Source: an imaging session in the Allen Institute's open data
# Inhibitory neurons that fall quiet during fast, high-contrast gratings

Cortical inhibition is usually pictured as a brake that presses harder as sensory drive grows. In the upper layers of this mouse's primary visual cortex, most inhibitory neurons did the reverse once a stimulus had been on for a moment. They were busy in front of a grey screen, quieter as a grating gained contrast, and quietest when it drifted fast. At eight cycles per second, 87% of them lost activity and only 5%, mostly in the lower part of layer 2/3, gained it.

When the stimulus was faint, the same population showed an odd shared preference. Two cells in three favoured both horizontal and vertical stripes over both diagonals. And slight fidgeting on the wheel came with as large a change in the population as the whole range of contrasts and speeds did.

## The cells and the experiment

Cortical inhibitory neurons fall into a few families. Parvalbumin cells inhibit the bodies of excitatory neurons. Somatostatin cells inhibit their dendrites and also most other inhibitory types. VIP cells mainly inhibit somatostatin cells, while Lamp5 cells, common in layer 1, spread a slow and diffuse inhibition. Because these families inhibit one another, a stimulus that excites one can silence another.

Here the calcium indicator jGCaMP8s was expressed in inhibitory neurons regardless of family, in a five-month-old female mouse from the Allen Institute's learning project. Eight planes, 32 to 290 µm deep and 400 µm wide, were imaged together about 11 times a second for an hour. They cover layer 1 and layer 2/3 and hold 531 distinct cells. The cells carry no family labels, so every family name attached to them below is a guess.

The session was passive viewing, with no task. The mouse saw 1,093 coarse, presumably screen-filling gratings drifting in eight directions, each lasting two seconds and followed by one second of grey. Two blocks varied contrast from 5 to 80% at a drift rate of 1 Hz. Two others varied drift rate from 1 to 15 Hz at 80% contrast. Six minutes of grey screen divided the session in half. The stored stimulus times ran 20 seconds early and were realigned, and the grating labels were reconstructed from the protocol and the cells' tuning.

The mouse hardly ran, advancing about five metres in the hour, but it rocked or nudged its wheel 18% of the time. Visual results refer to the 595 trials on which it was still, unless stated otherwise. Activity is given as percent change in fluorescence from a cell's baseline (ΔF/F), and differences as percentage points. The planes dimmed by 8–21% over the hour, so levels compare better within blocks than between them. No pupil or eye record was available.

## Strong, fast gratings suppress most of the population

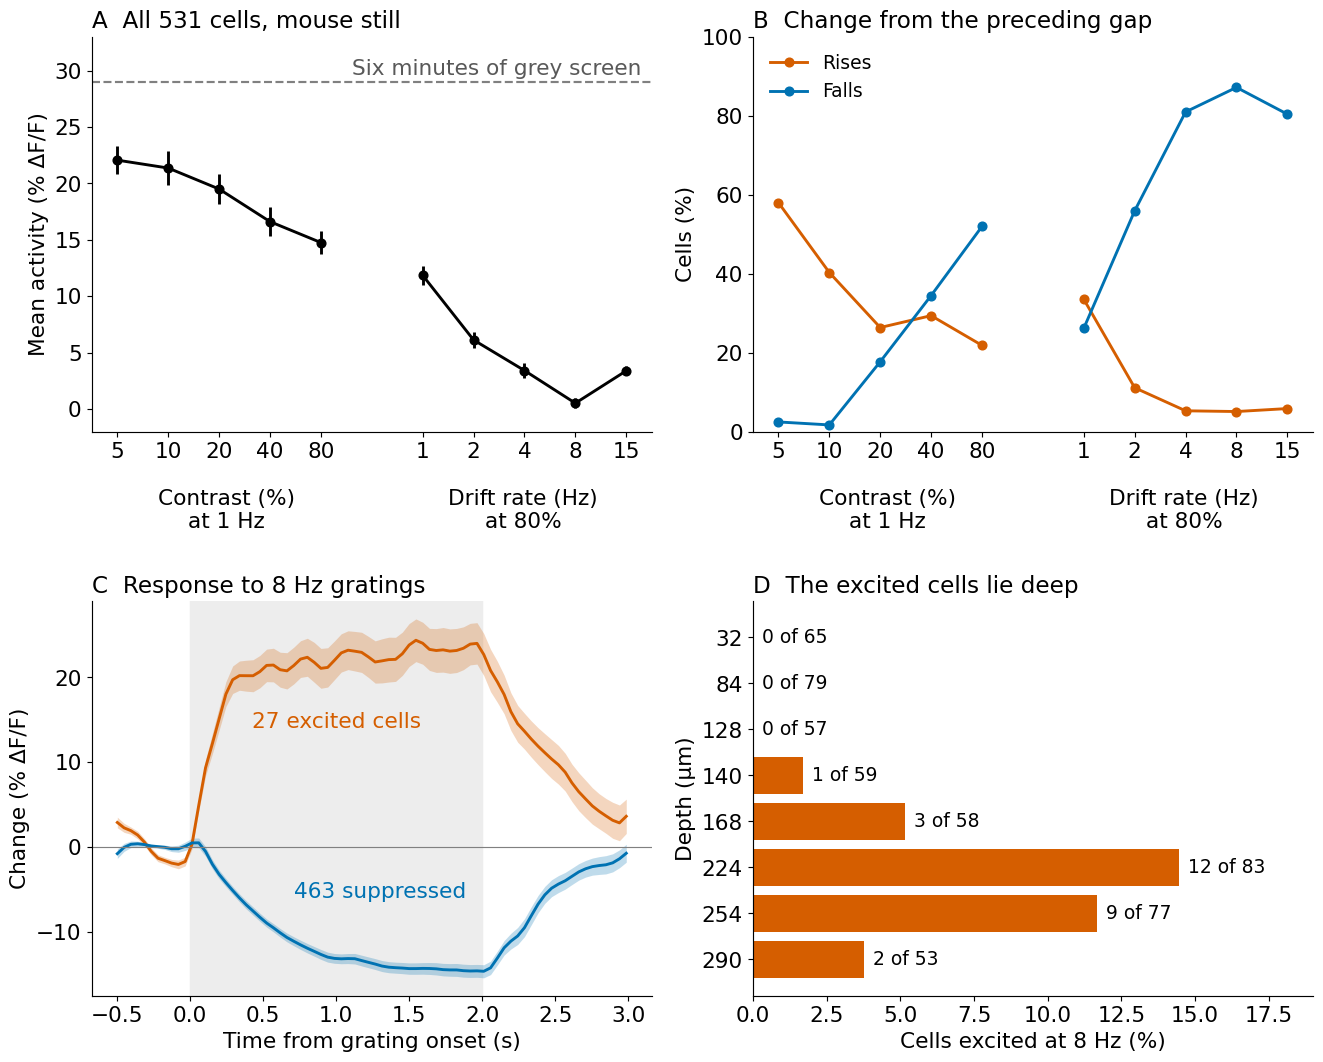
Mean activity during a grating fell from 22% at the lowest contrast to 15% at the highest (panel A). Of the 531 cells, 341 (64%) responded significantly more to 5–10% contrast than to 40–80%, and only 76 (14%) did the opposite. I will call these the low-contrast and high-contrast cells. The preference was stable, correlating at 0.92 across cells between the two halves of the session.

It took time to emerge, however. An 80%, 1 Hz grating first lifted the population by 6 points, peaking after a third of a second, and pushed it below its starting level only after about a second. In the first 0.4 s, 157 cells preferred high contrast and just 22 preferred low.

Speed deepened the suppression. Mean activity was 12% at 1 Hz, 6% at 2 Hz, 3% at 4 Hz and 0.5% at 8 Hz, and it recovered slightly to 3% at 15 Hz. At 8 Hz, 463 cells fell below their level in the preceding grey gap (panel B). The population still carried the stimulus: its pattern identified which of eight directions had been shown on 48% of held-out 8 Hz trials, against a chance level of 12.5%.

The fall was equally large in both halves of the session and persisted, somewhat reduced, while the mouse moved. It began within 0.2 s, too soon for darkening by dilating blood vessels, and it did not come from neuropil, the glow of surrounding axons and dendrites. Between 418 and 503 cells were suppressed whether all or none of that glow was removed. Firing events inferred from the calcium signal also fell on average, although this noisier measure reached significance in only 152 cells.

Part of this is expected. With similar gratings, Millman and colleagues (2020, eLife) found that VIP cells respond at low contrast and are suppressed at high contrast, whereas somatostatin cells need high contrast. But suppression in 87% of cells is hard to confine to VIP cells. Bugeon and colleagues (2022, Nature) found most inhibitory families predominantly excited, but their finer gratings of limited size lasted only half a second, about as long as the early rise seen here.

One explanation is that large, fast gratings withdraw the local excitation on which these cells live. Fast drift may simply drive the excitatory cells poorly. Mouse visual cortex also behaves as an inhibition-stabilised network, in which extra drive to inhibitory cells can end up lowering both excitatory and inhibitory firing (Sanzeni and colleagues, 2020, eLife). Excitatory cells were not recorded here, so this remains a hypothesis.

## A few deep cells go the other way

Only 27 cells were excited by 8 Hz gratings (panels C and D above). Twenty-three of them lay at 224 µm or deeper, in the lower part of layer 2/3, where they made up 11% of the cells. None was among the 201 cells in the top three planes. High-contrast cells did occur in those planes, 19 of them, but at this speed they did not rise above their level in the preceding gap.

The excited cells ignored 5% contrast, rose by 28 points at 80%, and kept responses of 15 to 22 points at every drift rate. Twenty-two of the 27 were high-contrast cells. They reached half their response in about 0.15 s and held it while the grating lasted. The suppressed majority took about 0.4 s to fall halfway, although the indicator itself falls more slowly than it rises.

The group is reproducible. All 23 cells that qualified in the first half of the session alone also rose in the second. Its size is less certain, ranging from 9 cells with no neuropil removed to 42 with all of it removed, and reaching 59 when the long grey period is the reference. In each case most or all were deep.

Their depth, need for contrast and response to a large stimulus fit somatostatin cells, though parvalbumin cells are also possible. Since somatostatin cells inhibit other interneurons and send axons up to layer 1, a small deep group could quieten the whole column above it. The opposite time courses fit that idea, but the majority was no quieter on trials when these cells happened to be more active.

## Faint gratings reveal a shared bias for horizontal and vertical

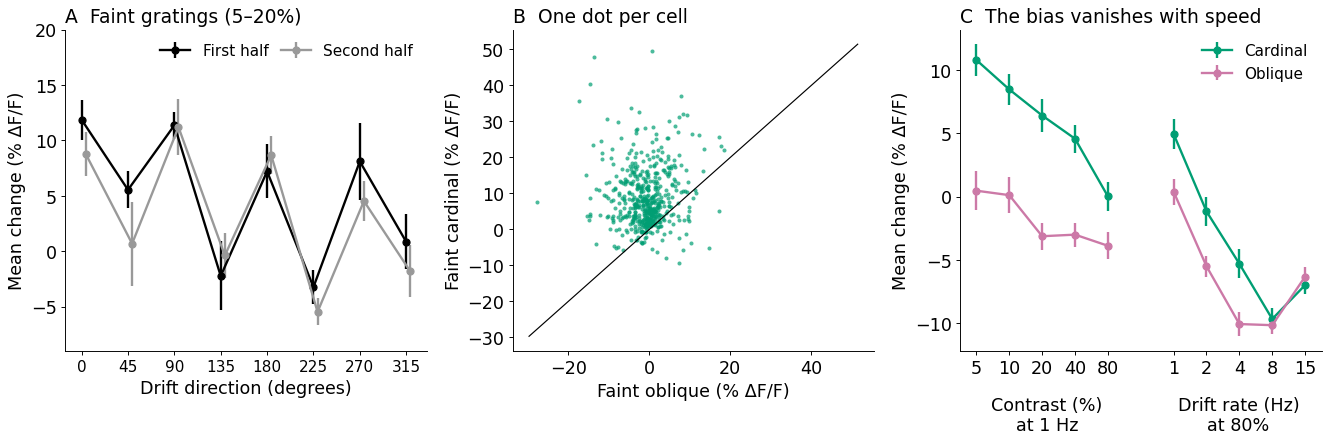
At 5–20% contrast, the population's direction tuning had four peaks (panel A). Every cardinal direction, meaning horizontal or vertical drift, produced more activity than every oblique one, assuming that the protocol's directions start at 0° as usual. The average gap was 9.5 points, larger than the 7 points separating the lowest and highest contrast. It was 8.9 points in the first half of the session and 10.3 in the second.

Four peaks could arise from mixing horizontal cells with vertical cells, but here single cells had all four. In 352 cells (66%), both cardinal axes beat both oblique axes. Shuffled trials gave 17% on average, and only seven cells showed the reverse pattern. Overall, 372 cells significantly preferred cardinal gratings and nine preferred oblique ones; panel B shows how one-sided the population was. The bias appeared at every depth and survived full removal of neuropil in 309 cells. The mouse moved no more for one kind of grating than the other, and the gap was still 9.2 points when it did move.

The bias was strongest for weak, slow stimuli (panel C). It shrank to 4–5 points at 80% contrast and vanished at 8 and 15 Hz, where the cells may simply have had no further to fall. It took about 0.7 s to reach half its size in fluorescence, but only about 0.2 s in inferred firing, so that slowness is largely the indicator's.

Much of it may be suppression by oblique gratings. Compared with occasional trials on which the screen stayed grey, 5% cardinal gratings added 3.5 points and 5% oblique gratings removed 6.5. Only eight such blank trials were available, so each figure is uncertain by 2–3 points.

Cardinal orientations are known to be over-represented in mouse visual cortex, and mice initially discriminate them better (Wiesbrock and colleagues, 2022, Frontiers in Cellular Neuroscience). An interneuron that pools many excitatory neighbours would lose their individual preferences and keep their common bias, giving four peaks. Eye movements that follow the stripes, or some property of the display, are rivals that this session cannot exclude. The strong front-to-back preference that Millman and colleagues found in VIP cells did not dominate this mixed population. They too found that response weak in stationary mice.

## A grey screen is not rest, and each grating leaves a trace

During the six grey minutes the mouse was almost motionless, yet mean activity was 29%. The still grating periods on either side averaged 17%: 10% in the drift-rate block before and 20% in the contrast block after. The two contrast classes pulled apart. Low-contrast cells doubled their activity, from 18 to 37%, while high-contrast cells dropped from 17 to 2%. One class may hold the other down while patterns are on the screen, although across repeats of a grating the two tended to rise and fall together (correlation 0.3–0.4).

Some of the grey-screen activity was probably a rebound from long stimulation, or a change in arousal. It declined from 38% in the first minute to 24% in the last. And in the 20 seconds before the session's first grating, activity was only 9%, although the baseline is least certain there.

One second between gratings was too short for recovery. After an 80% grating, activity during the next grating was 11 points lower than after a 5% grating. Two gratings later the difference had faded to about 3 points. Slow calcium decay exaggerates this memory: inferred firing was reduced by 20% (standard error 7%) on the next trial, and not at all after that.

This carry-over changes what a response means. The rise that many cells showed at 5% contrast was, averaged over directions, no larger than the rise on the few blank trials, so much of it may be recovery. The identical 80%, 1 Hz grating lowered activity by 1.9 points among fainter gratings but raised it by 2.5 points among faster ones, which had left the cells at a lower starting level.

## The circuit rings when a slow grating ends

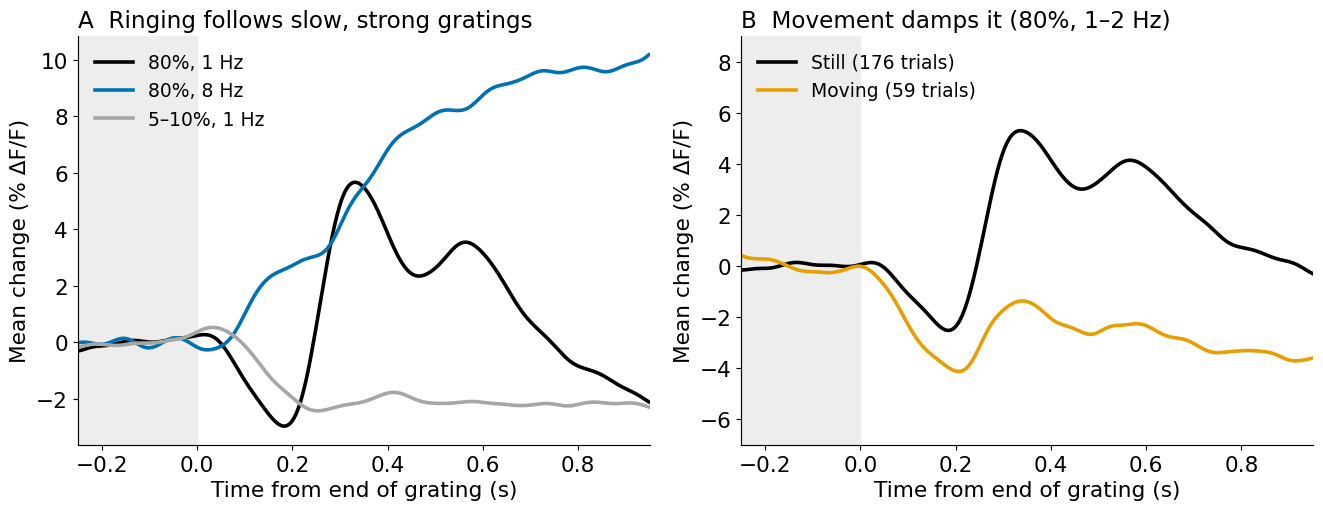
When a high-contrast 1 Hz grating disappeared, the population did not settle smoothly (panel A). Activity dipped at 0.18 s, surged at 0.33 s, dipped at 0.46 s and rose again, by only about 1 point, at 0.56 s. That is two cycles of a heavily damped rhythm near 4 Hz. The timing repeated to within about 20 ms between the two halves of the session.

After 80% gratings at 1–2 Hz, the first rebound measured 7.7 points from trough to peak. It occurred on 84% of still trials, at every depth, and significantly in 400 cells. The inhibitory neuropil rang too, and removing all of its glow left a 4-point rebound, significant in 315 cells. Faint gratings produced no rebound, and 8 Hz gratings were followed by a steady climb out of suppression. Ringing is therefore not simply release from suppression, since the most suppressive stimulus did not produce it.

During movement the rebound was a third as large, 2.6 points, while the first dip was intact (panel B). The dip may be the loss of visual input, and the rebound something that the resting brain adds. Visually evoked 3–5 Hz oscillations are known in awake mouse visual cortex (Einstein and colleagues, 2017, Journal of Neuroscience) and have been tied to the loop between thalamus and cortex (Nestvogel and McCormick, 2022, Neuron). My guess is that the sudden end of a slow grating lets thalamic cells pause and then burst, recruiting most upper-layer interneurons at once.

## Fidgeting rivals the whole range of gratings

On the 196 trials with clear movement, the median wheel speed was only 1.2 cm/s. Even so, 478 cells (90%) were more active than on still trials with the same grating, and nine were less active. The mean increase was 23 points, about the same as the difference between the most and least favourable contrast and speed. A fidgeting mouse viewing 8 Hz gratings had as much inhibitory activity (23%) as a still mouse viewing the faintest ones (22%).

The increase began just before the wheel turned and reached half its size within about 0.1 s of the first movement. It was similar at all depths, 20 to 27 points. It was larger in low-contrast cells (27 points) than in high-contrast cells (11). The cells that strong stimuli suppress are thus the ones that movement lifts most, as expected of VIP cells and other arousal-sensitive types. With so little actual locomotion, arousal is a more plausible cause than running itself.

## Some cells mark the start of restlessness, others its duration

Even with a grey screen and a motionless mouse, the cells fluctuated together. One pattern, in which nearly all rose and fell as one, accounted for 17% of the variance. A second accounted for 8%, against about 3% expected by chance, and it sorted the cells along a continuum. In held-out time, cells at the same end of this continuum correlated at about 0.3, while cells at opposite ends were unrelated (0.02).

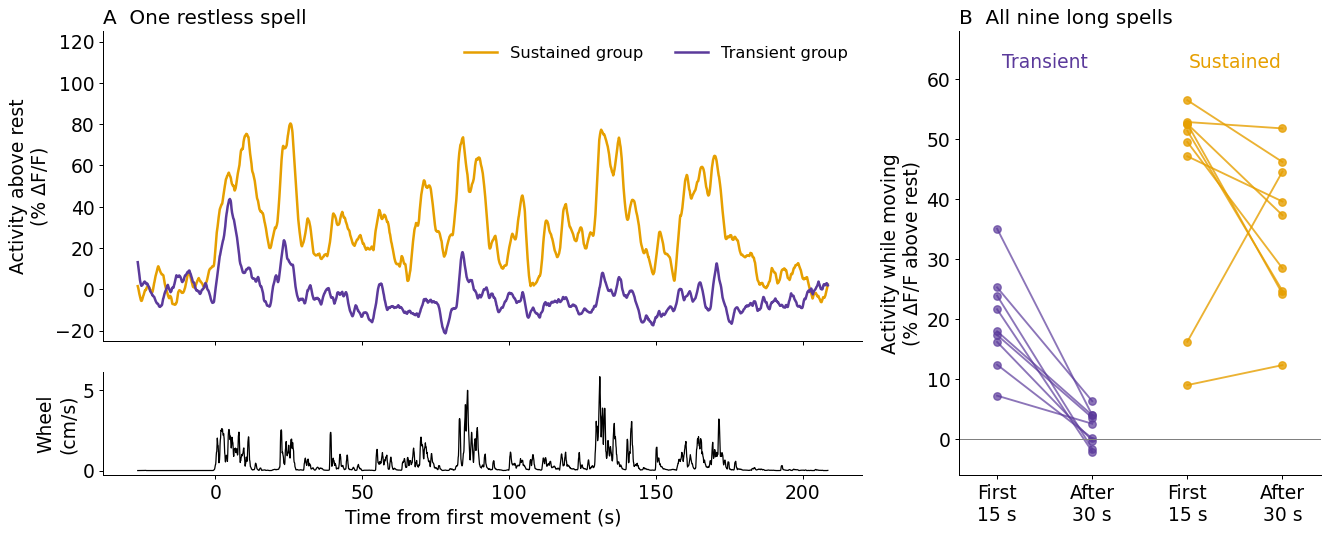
The 80 cells at each end, chosen from stillness alone, behaved differently when the mouse became restless during the gratings. One group was sustained and followed each bout of movement for minutes. The other was transient: it surged with the first bouts and then sank (panel A). Later bouts still lifted it by about 12 points, but in the pauses between them it lay about 10 points below rest.

Across the nine long restless spells, the transient group stood 20 points above rest during movement in the first 15 seconds, but only 2 points above during movement after 30 seconds. It declined in all nine (panel B). The sustained group declined in seven, from 43 to 34 points on average, a change that was not significant. Wheel speed was about 1.5 cm/s both early and late. Nine spells are few, and the difference between the groups was weaker when spells were allowed to include longer pauses.

The groups were intermingled, with a tilt in depth. The top three planes held 42 transient and 27 sustained cells, and the bottom three held 21 and 44. Position on the continuum was unrelated to contrast preference, so this is a separate way in which the cells differ. Vertical brain motion is an unlikely cause. Forty cells were visible in two planes 12 µm apart, where such motion should tend to push the two views in opposite directions, yet both views gave the same position on the continuum (correlation 0.94).

Two arousal signals with loosely similar time courses are known. After a mouse starts walking, noradrenergic axons in cortex begin to quieten while cholinergic axons stay active (Reimer and colleagues, 2016, Nature Communications). The two groups may weight these signals differently. Alternatively, the transient cells may adapt, or be gradually inhibited by the sustained ones, which would explain their fall below rest.

## What this session suggests

In this one mouse, upper-layer inhibition was not a single quantity that tracked stimulus strength. A large population was most active when the screen was empty or faint and the animal was stirring, while a small, deeper population needed contrast and stayed active even when the grating drifted fast. Counting cell bodies does not measure the inhibition that excitatory neurons receive, because a few active cells may deliver a great deal and many of the suppressed cells may themselves target other interneurons. What the recording does show is that which inhibitory cells are at work changes with contrast, speed and small movements.

